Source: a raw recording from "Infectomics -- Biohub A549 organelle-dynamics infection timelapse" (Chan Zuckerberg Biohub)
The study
Live A549 human lung adenocarcinoma cells carrying a fluorescent organelle reporter are imaged in 3D over time on Mantis, a label-free and light-sheet fluorescence microscope, uninfected or with Zika or dengue virus. With this marker, 12 uninfected and 12 dengue fields are listed.

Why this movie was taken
It is one field of that collection, made to follow organelles during infection, and was not chosen for what it shows. Well C4, dengue virus, MOI 5. Top panel: TOMM20 (mitochondria, green) and mCherry viral infection sensor (magenta). From general knowledge, not the record, such sensors are anchored in the endoplasmic reticulum and move into the nucleus when cut by the viral protease. Bottom panel: label-free phase of the same field, one plane. 50 frames, 28 min apart, from 4.5 to 27.37 h after infection (taking the archive's 'hours post perturbation' as the first frame); 0.189 µm per pixel. Fluorescence is a projection that may not span the cells' depth, with fixed contrast and gamma 0.7; the brightest parts can saturate. Bleaching, drift and focus are uncorrected. Other fields of this well may show the same cells.

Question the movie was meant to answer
Do sensor location, mitochondria and cell shape change after dengue virus is added, and if so when and in which cells?

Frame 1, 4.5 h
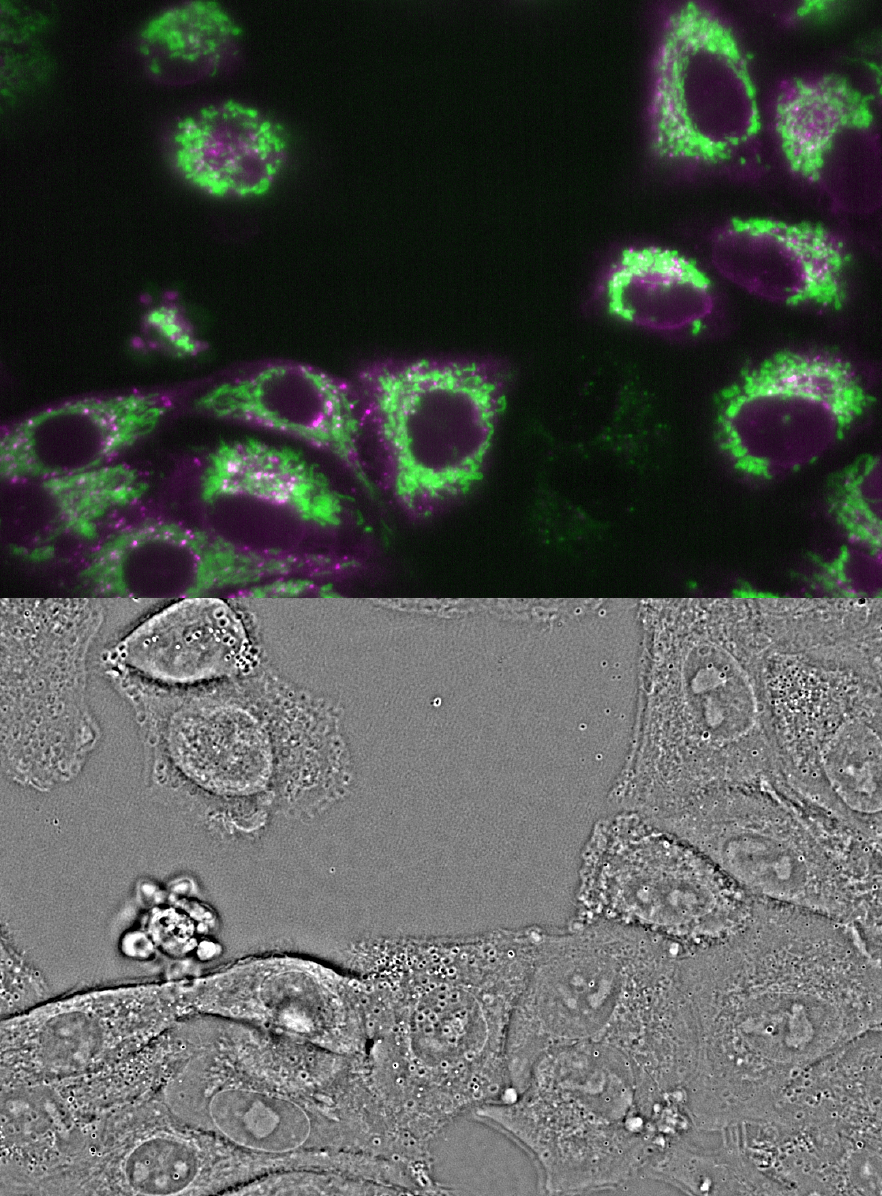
These A549 lung epithelial cells have been exposed to dengue virus, which enters by endocytosis, translates its RNA genome at the endoplasmic reticulum (ER) and remodels that membrane into replication sites. The viral protease NS2B-NS3 works there, so an ER-anchored sensor should release mCherry to the nucleus once enough protease accumulates. TOMM20, in the mitochondrial outer membrane, reports the network that supplies ATP and carries MAVS antiviral signalling; in other work, dengue proteases and NS4B alter its fission and fusion.

At 4.5 h most cells look healthy: they are spread and attached, with clear nucleoli in phase and mitochondria packed around the nucleus as threads and short rods. The sensor is mostly cytoplasmic, diffuse plus bright puncta that are probably endolysosomal or aggregated reporter. Several nuclei, especially among the cells right of the gap, already carry a faint haze; this could be uncut sensor above or below the nucleus, or leaky cleavage, so it serves as the baseline rather than proof of infection. Two neighbouring cells barely express either reporter and can be judged only by shape.

One small cell at the edge of the gap is blebbing, with its mitochondria collapsed into a clump, consistent with apoptosis. Dengue protein is usually scarce this early, so its death probably has another cause.

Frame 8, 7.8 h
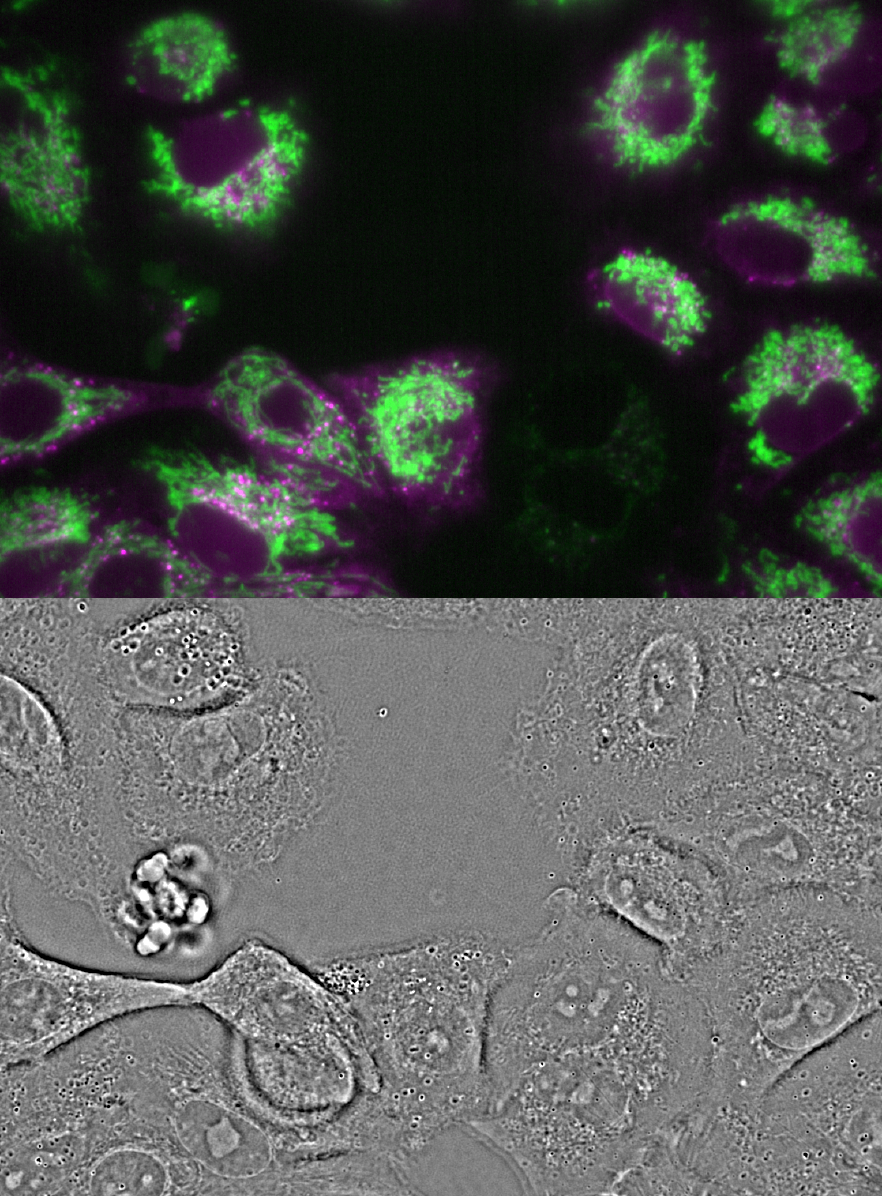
The population is still behaving like healthy, growing epithelium, with no convincing sign of viral protease activity. At the upper right a cell rounds up at 6.4 h, appears as two round daughters by 6.8 h and has respread by 7.8 h. Each daughter inherits TOMM20-labelled mitochondria, so any infection has not stopped this cell from dividing. Cells bordering the gap extend thin lamellae into it, with a transient ruffle near 7.3 h, which is ordinary A549 motility.

The sensor remains mainly cytoplasmic and punctate in the lower-left cells, whose nuclei stay comparatively dark. In the spread cell at upper left, mitochondria move to one side and expose a hazy nucleus; that is probably unmasking, since its haze resembles the baseline on the right. Mitochondria elsewhere shift around nuclei but stay threadlike, without general fragmentation.

The blebbing cell abruptly loses most TOMM20 signal between 6.8 and 7.3 h, while its blebs persist in phase. Late membrane rupture could explain this, as could the loosened corpse lifting out of the imaged depth.

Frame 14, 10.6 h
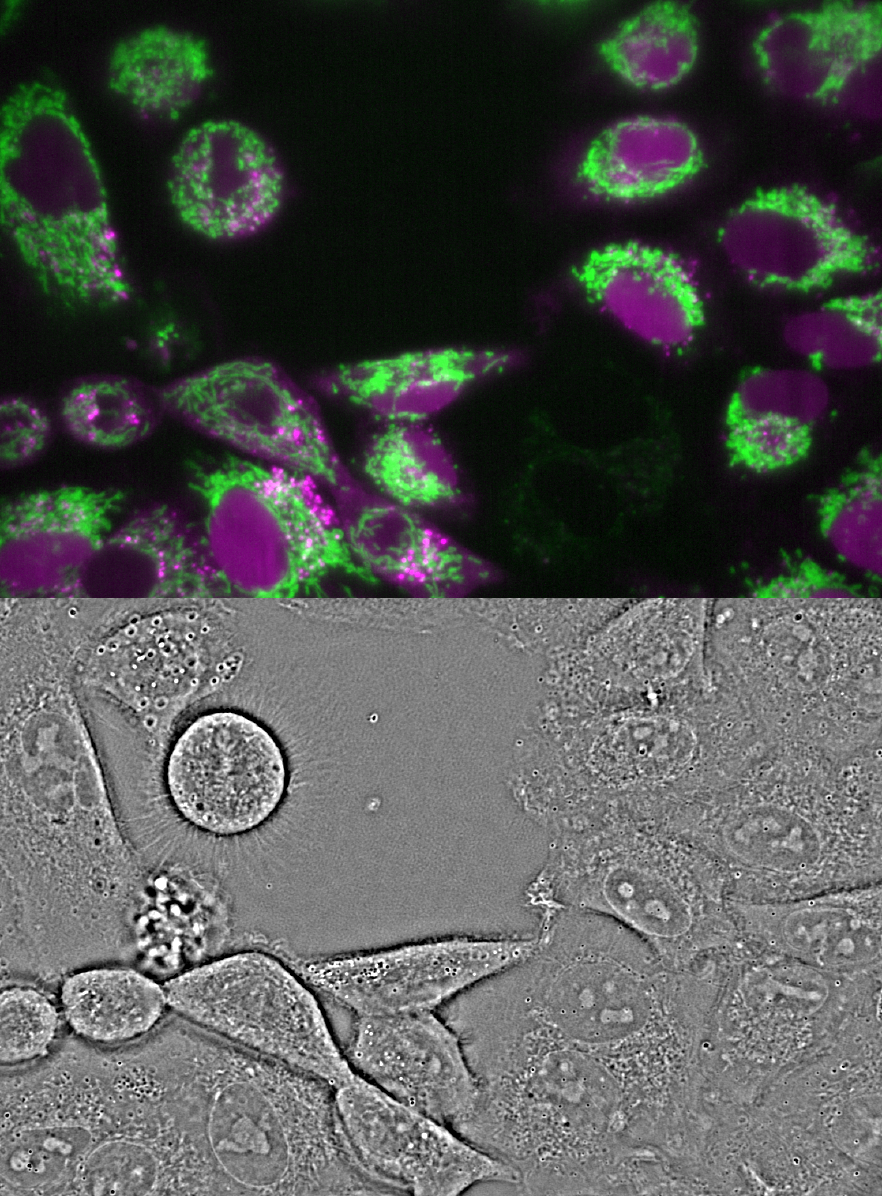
The first convincing signs of viral protease activity now appear, cell by cell. Nuclear mCherry climbs steadily from about 8.2 h in the large lower-left cell, the spread upper-left cell and the cell at the gap's right edge, rising roughly 2.5-fold since 7.8 h and overtaking nearby cytoplasm. This fits NS2B-NS3 freeing the sensor for nuclear import. A similar ER-anchored reporter moved into the nucleus from about 8 h after dengue infection [PMC9640912]. Leaky cleavage is unlikely, because nuclei in uninfected fields stay well below their cytoplasm. The upper-left rise suggests its earlier haze was not only unmasking, as I had proposed. The elongated lower-left cells keep dark nuclei, perhaps because infection is later or absent there.

Division continues: four cells round up and yield daughter pairs between 8.7 and 10.6 h, and the upper-left cell rounds at 10.6 h. Its nuclear signal disperses, probably because the envelope has broken down, so this is not sensor recovery. The upper-right daughters show brighter nuclei than their mother did at 7.8 h, consistent with re-import of freed sensor. Mitochondria become short and scattered in rounded cells, as expected in mitosis, but interphase networks remain threadlike even around bright nuclei.

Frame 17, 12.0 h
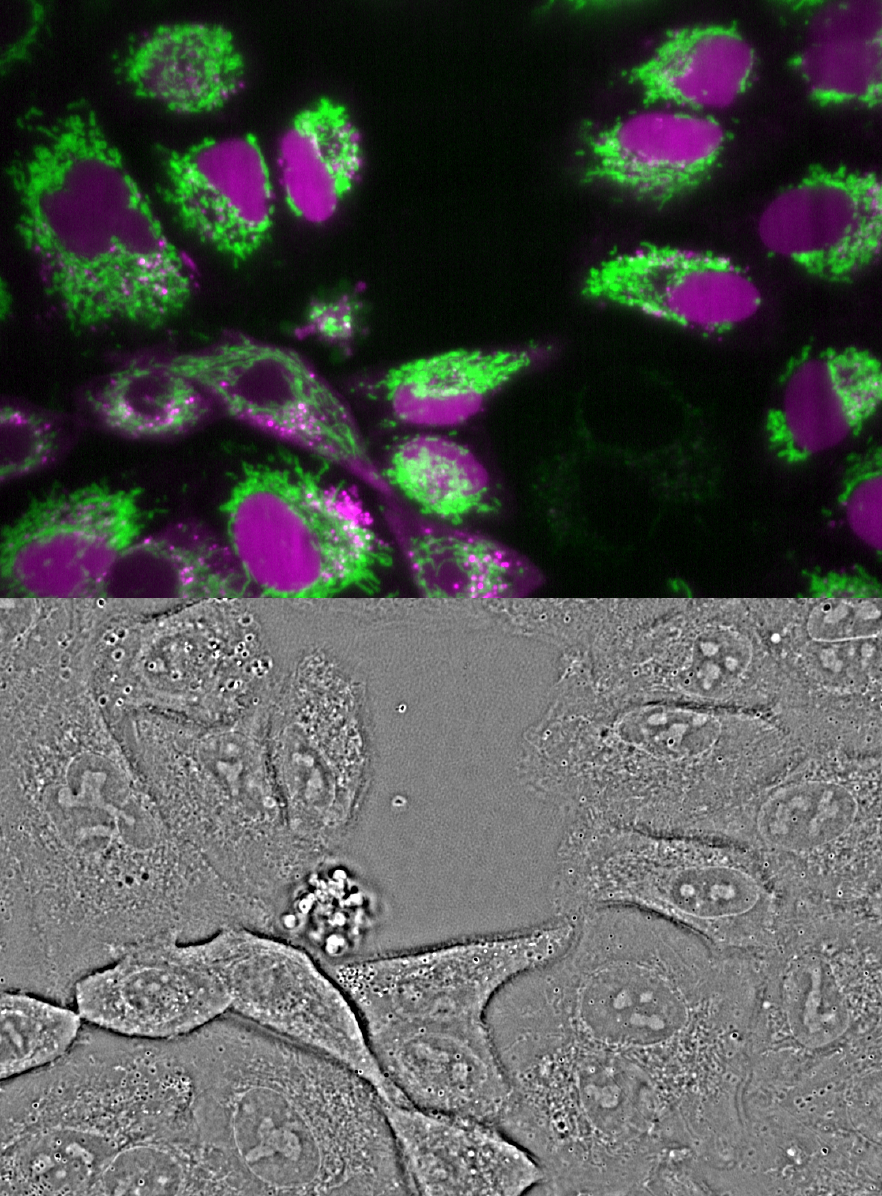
The upper-left cell completes division, and its daughters quickly rebuild nuclei that concentrate the sensor. Mitotic mCherry was dispersed at 10.6 h; by 11.0 h it fills both daughter nuclei, and these brighten further by 12.0 h as the cells respread. Such fast recovery points to soluble, import-competent sensor already cut before mitosis, supporting my reading of dispersal. Continued cleavage may add to the later rise. TOMM20 again marks short threads and rods, so the scattered mitotic mitochondria were temporary.

The small paired cells among the lower-left elongated group, probably recent daughters, also flatten but keep dark nuclei. Division alone therefore does not load nuclei with sensor, and uninfected daughters likewise keep dark nuclei; these cells probably have little or no protease activity. Release elsewhere is still building: the large lower-left nucleus gains about 40% since 10.6 h, and nuclei right of the gap gain between about 10 and 60%.

The apoptotic corpse shifts along the gap and regains TOMM20 signal by 11.5 h, so its earlier loss was at least partly movement out of the imaged depth rather than complete loss through rupture.

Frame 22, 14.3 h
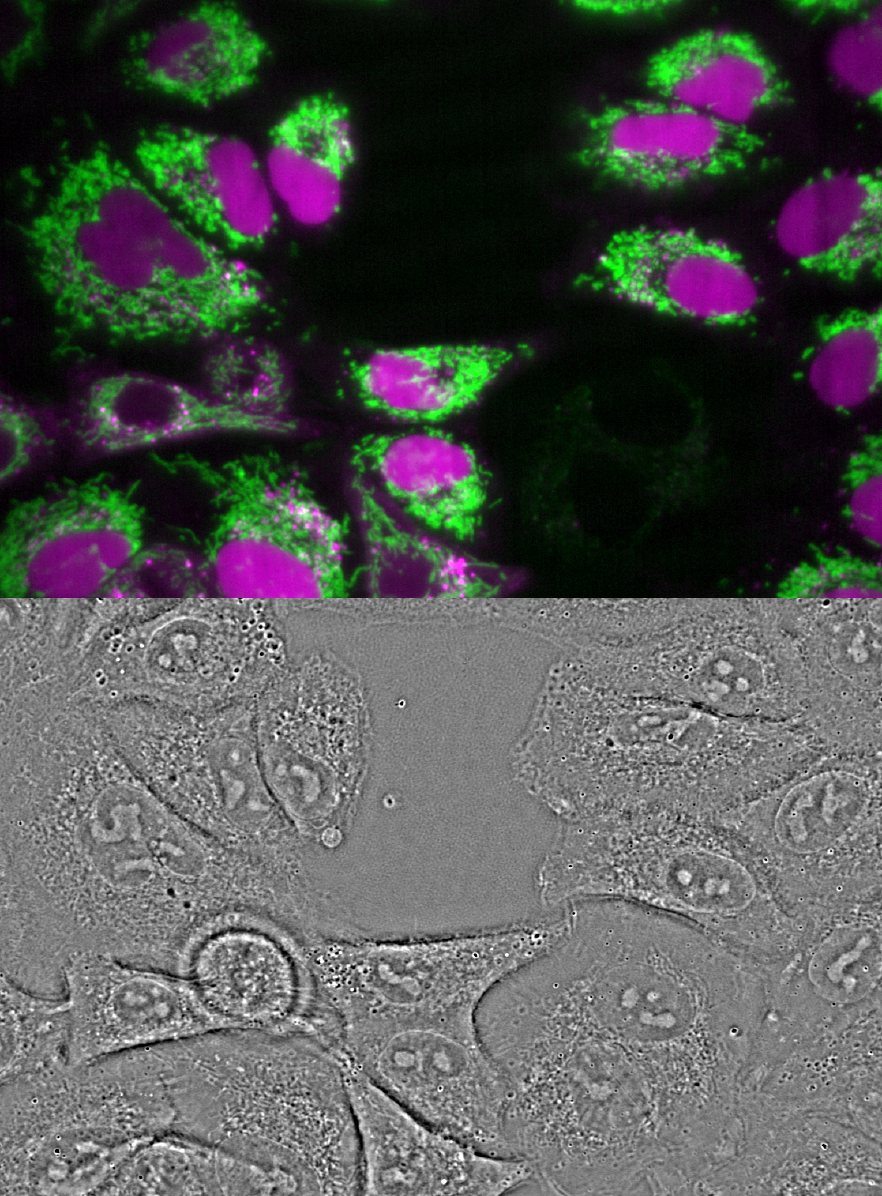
Protease-like sensor release is spreading and deepening in most cells, while the elongated lower-left cells still show none. In the two cells below the gap, nuclear mCherry becomes bright and clearly outlined by 14.3 h. In the lower one, mitochondria also slide off the nucleus, so unmasking exaggerates the rise. Most other bright nuclei gain a further tenth to two fifths since 12.0 h, and one near the right edge roughly doubles, so freed sensor is still accumulating there faster than it is lost. The droplet-rich cell at upper left shows a faint nuclear signal, but its level does not rise over the interval, so the nucleus simply becoming exposed is likelier than new cleavage.

One elongated cell keeps a dark nucleus and long mitochondrial threads through 13.8 h, then rounds up within one frame. Its smooth, unblebbed outline and scattered mitochondria suggest mitotic entry rather than virus-induced death, though no chromosome plate is resolved. Its neighbour stays spread, with a dark nucleus. Interphase mitochondria in bright-nucleus cells show no new collapse.

The corpse slides along the epithelium and leaves the field by 14.3 h, consistent with detachment.

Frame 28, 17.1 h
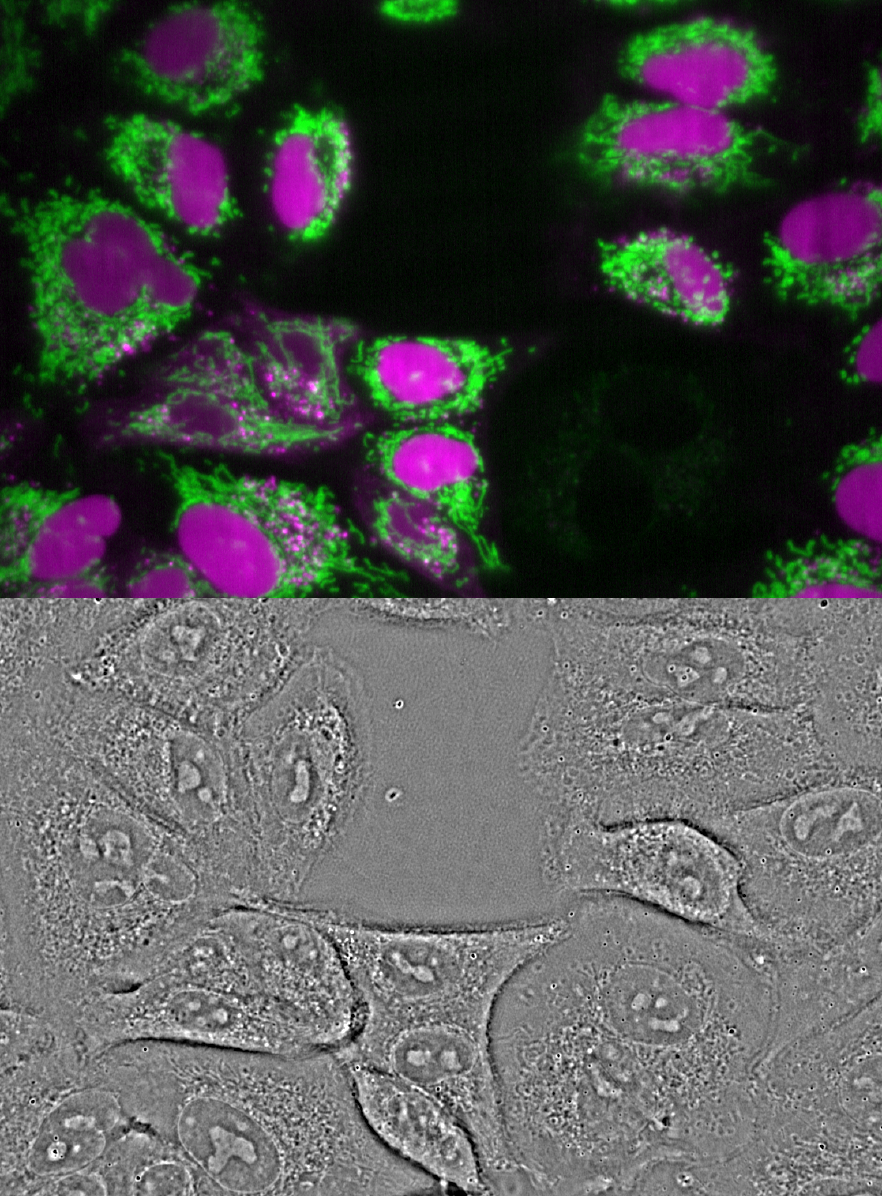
Protease-like sensor release stays strongly uneven, and even the low-release lineage keeps cycling. The rounded elongated cell from 14.3 h appears as two daughters by 14.8 h, confirming mitosis. Both respread with long, threadlike mitochondria, so neither lineage nor division has triggered fragmentation. Their nuclei stay much darker than their neighbours', although they and their spread neighbour gain a slight haze by 16.6-17.1 h, either early cleavage or uncut sensor overlying the nucleus in these crowded, thicker cells. The cell below them also rounds at 15.2 h and respreads, probably after dividing, with its sister at the field edge.

A small cell at the bottom edge loads its nucleus step by step: dark at 14.8 h, it has about doubled its nuclear mCherry by 15.2 h and tripled it by 17.1 h, suggesting later protease onset. The two bright cells below the gap brighten a little more, while most earlier-loading nuclei level off or dip, so release there is now slowing or balanced by loss.

Right of the gap, a bright-nucleus cell retracts from about 15.2 h, drawing mitochondria and puncta over its nucleus. Its nucleoli persist, so this could be contraction, motility or early cytopathic change.

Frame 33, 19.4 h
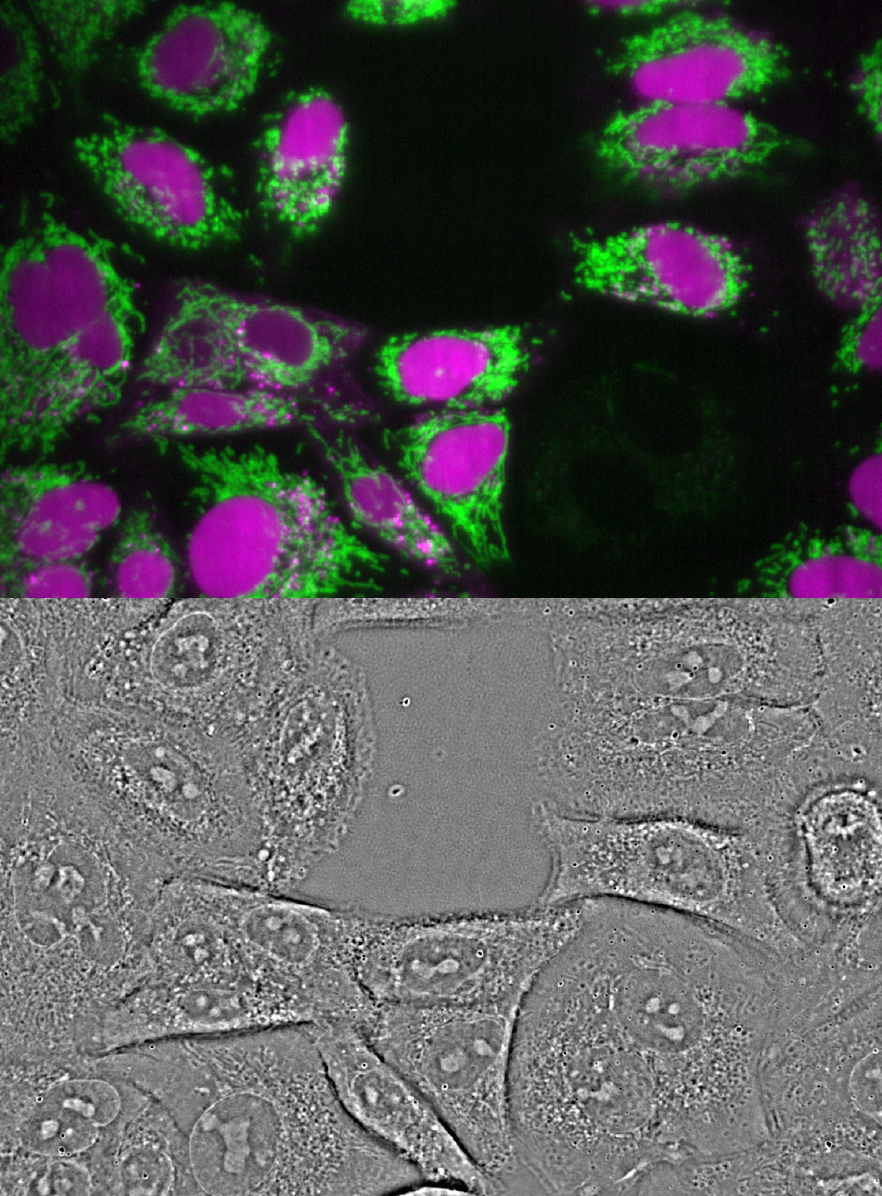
The low-release elongated lineage now begins to load its nuclei with sensor, hours after its neighbours. In the lower elongated cell nuclear mCherry more than doubles between 17.1 and 19.4 h; it rises by about half in the spindle-shaped cell below it and more weakly in one upper daughter. In the first two it gradually fills an even, outlined nucleus that exceeds nearby cytoplasm by 19.4 h. This favours late, weak cleavage over my alternative of overlying uncut sensor, although the cells flatten and mitochondria slide aside, so unmasking contributes. The other daughter stays dim. Long mitochondrial threads persist, so release begins without fragmentation.

A bright-nucleus cell at the right edge rounds between 18.5 and 19.0 h. Its sensor disperses and its mitochondria scatter, as in earlier divisions, so this is probably mitosis despite apparent protease activity; no daughters are visible yet, so death remains possible.

The cell that retracted right of the gap respreads and uncovers its bright nucleus, making reversible contraction or motility likelier than cytopathic damage. At the gap's left edge, a nucleus shifts to one end of its cell, away from the mitochondria and puncta.

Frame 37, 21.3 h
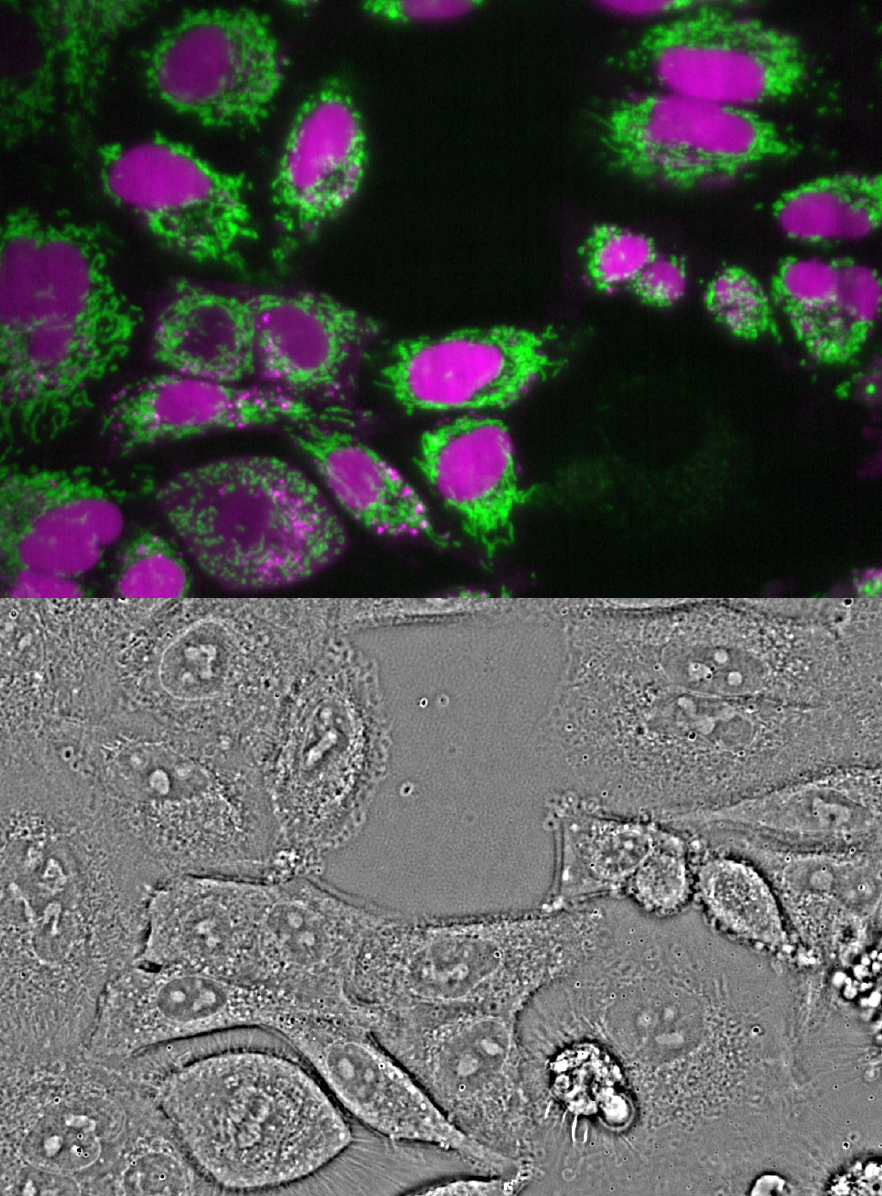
Cell death now reaches cells that have released their sensor, while others with released sensor still divide, sometimes abnormally. Two bright-nucleus cells at the right edge collapse into blebbing bodies, one by 20.4 h and the other by 20.8 h, consistent with apoptosis late in infection. One of the barely expressing pair also shrinks into a blebbed clump by 20.4 h. Its faint reporter leaves its infection status unknown, so virus is not established as the cause.

The rounded right-edge cell has two daughters by 19.9 h, confirming mitosis; the lower one appears to hold two nuclear bodies. The cell at the gap's right edge disperses its sensor at 19.9 h, rounds, then splits into three blebbing bodies, which persist as three small cells; at least two concentrate mCherry again. This suggests tripolar mitosis rather than death. Such errors occur in cancer cells anyway, so dengue need not be responsible.

The large lower-left cell disperses its sensor at 21.3 h, probably entering mitosis. The late-loading elongated cells brighten further, with one upper daughter still dim.

